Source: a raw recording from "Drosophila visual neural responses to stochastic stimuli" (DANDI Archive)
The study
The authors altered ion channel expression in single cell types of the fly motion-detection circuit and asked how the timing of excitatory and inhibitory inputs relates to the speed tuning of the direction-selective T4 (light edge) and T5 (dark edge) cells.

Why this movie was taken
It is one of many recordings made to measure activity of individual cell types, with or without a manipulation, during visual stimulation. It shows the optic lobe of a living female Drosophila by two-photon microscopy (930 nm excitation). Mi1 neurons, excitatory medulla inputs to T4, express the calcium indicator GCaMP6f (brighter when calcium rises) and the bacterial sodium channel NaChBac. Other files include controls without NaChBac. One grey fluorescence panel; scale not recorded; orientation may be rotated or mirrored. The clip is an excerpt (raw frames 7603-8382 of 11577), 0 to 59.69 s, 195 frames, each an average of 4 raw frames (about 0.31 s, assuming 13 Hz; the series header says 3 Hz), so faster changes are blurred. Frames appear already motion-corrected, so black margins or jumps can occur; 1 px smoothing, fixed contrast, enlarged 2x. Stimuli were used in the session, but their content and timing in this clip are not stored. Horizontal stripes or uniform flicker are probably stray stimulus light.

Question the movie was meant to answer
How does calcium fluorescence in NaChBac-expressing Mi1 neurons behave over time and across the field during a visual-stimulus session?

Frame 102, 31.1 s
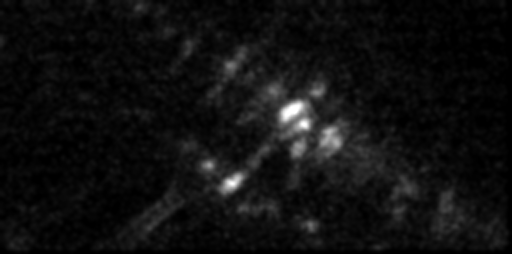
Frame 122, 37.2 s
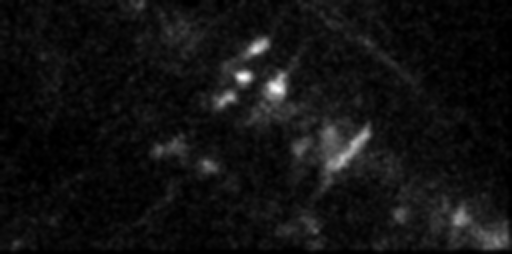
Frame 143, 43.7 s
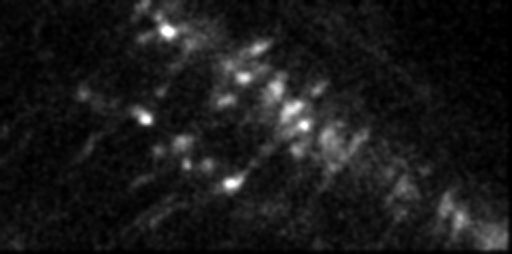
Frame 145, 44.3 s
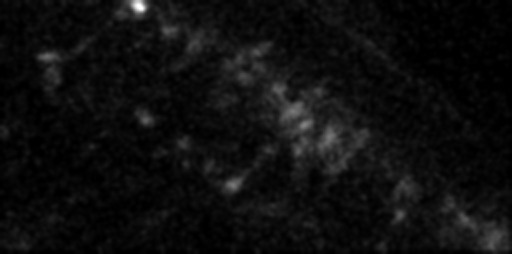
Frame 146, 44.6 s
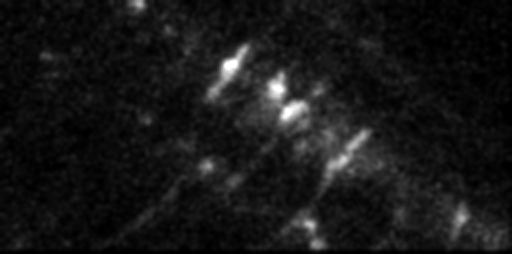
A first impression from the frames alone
A faint outer fibre seems to light up with the three-bead cell and may be its cell-body fibre, which would fix which layer is which. Seen: a thin, straight process outside the band is visible at 23.7, 27.1, 32.3, 37.2, 45.8 and 55.4 s. The beads are bright in these frames or have just been active. The fibre is absent or much weaker at 30.5, 44.6 and 51.1 s, when the crossing profile is active without the beads. The notes do not describe it. Known: Mi1 somata lie in the medulla cortex, distal to M1. Inference: if this is a cell-body fibre, the main band is distal (probably M1), the second layer is probably M5, and neurites continuing past it head for M9-10. This matters because only M9-10 calcium is close to the output onto T4. The fibre runs almost parallel to the band, so it could also belong to another cell or to a tract.

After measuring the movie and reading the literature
Faint outer fibre does not follow bead cell
A faint fibre beside a layer of fly visual nerve cells seemed to flash with one three-beaded cell, but across the whole one-minute clip it does not follow that cell in particular, while two shorter fibres on the same side do follow nearby branches and hint at, without proving, where the cell bodies lie.

What could not be tested comes first. No z-stack exists here, so no fibre was followed to a soma or into an arbor. Whose fibre it is, and which layer is which, stay inferences.

Mi1 somata lie in the medulla cortex and send a neurite into the medulla (established knowledge; PMC7426427, a check, describes this for medulla neurons). The first reader proposed that a faint outer fibre belongs to the three-bead cell and so marks the distal side.

The fibre is real: a narrow ridge outside the band whose three segments brighten together. All six quoted bright frames are bright and two of three dim frames are dim.

The specific pairing does not hold. Raw correlation with the beads is 0.23, against 0.58 with the mean of the other arbors. With that shared activity removed it is -0.02, rank 19 of 30. Lags and slow decay do not rescue it. The fibre exceeds its median at 11 of 21 bead peaks (chance 10.4) and at 7 of 18 bead-specific events (chance 8.9). Some raw measures favour the reader: the correlation passes a shift test (p 0.034), and beads exceed their median at 16 of 21 fibre peaks (p 0.017). Band-wide activity can account for both. An injected bead signal was recovered in 18 of 21 trials at weight 0.4 but 9 of 21 at 0.2, so a weak link is not excluded.

The same test finds positive cases. Two shorter neurites on the outer side each match one region after correction for 30 regions and in both halves: N2 the arbor near (277,85), coincident at 16 of 28 peaks (chance 7.0), and N1 the crossing profile, 11 of 22 (chance 5.5). N1 with the beads does not pass.

The long fibre is most likely another cell's neurite, or a bundle. Two regions pass as partners and the best one changes between halves, so I name no owner.

The layer reading rests on N1 and N2 leaving outward, and on neurites passing the second layer on the other side. I give it 65%. Thin outer fibres in two of five other movies and bright bodies in three fit by eye, but none of five fibres measured in two of them gave a specific match.

Could processing have made this? Averaging four frames blurs fast timing but cannot hide co-activity on the 0.3-s scale; one optical plane can superimpose cells; regressing shifts changes nothing; a one-minute excerpt limits power and may not represent the session. The six-frame coincidence is a selection effect of a few bright frames.

The source paper could not be opened; the record does not mention this.

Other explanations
Fibre is the bead cell's own cell-body neurite: about 7%. For: 6 of 6 quoted frames, raw r 0.23 (p 0.034), beads above median at 16 of 21 fibre peaks. Against: partial r -0.02, 7 of 18 bead-specific events (chance 8.9), no lag or slow decay helps. A weak link below about r 0.3 is not excluded.
Bundle of several cells' neurites: about 28%. For: r 0.58 with the mean of other arbors, two regions passing the family-wise test, changing best partner. Against: one narrow ridge with co-varying segments.
Non-Mi1 or off-target process, or tract: about 12%. Nearly parallel to the band; not excluded.
Scattered light or motion: about 3%. Regressing x-y shifts leaves the partials at 0.32 (lower-right arbor) and -0.02 (beads); displaced lines do not reproduce the pattern.
Main band is M9-10 (outer side proximal): about 25%. No soma in view; but Mi1 processes beyond M10 would not be expected. The remaining 10% is another layer assignment.

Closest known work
PMC7426427 (passages read), nearest: somata of medulla neurons lie in the medulla cortex and send neurites into the neuropil; newborn Mi1 lie innermost. Same anatomy; larval/developmental, no calcium.
PMC6079023 (passages read): Mi1 calcium from layers 8-10; no cell-body neurites.
PMC13211874 (passages read): Mi1 axon-terminal GCaMP6f responses; other question.
PMC5435463 (passages read): EM of Mi1 input to T4 in M10; no activity.
Left as new: only the activity match of two outer neurites to arbors in one fly, a minor use of known anatomy.

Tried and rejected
Bead link via lag, slow decay, background subtraction, other-arbor regression and event counts: none supports it, except raw measures carrying shared activity. N1 as a bead-cell neurite: not supported after correction for 30 regions. Assigning L to one arbor: dropped, since two regions pass and halves differ. F2 and the inner fibre: too weak to assign. Fibres in 15983121 have no detectable signal (lag-1 about -0.05), so that null is uninformative; those in 15982617 exceed the shift null but are not specific. L is also negatively related to the crossing profile (partial -0.26, p 0.006); partly a by-product of removing the mean, and not interpreted.

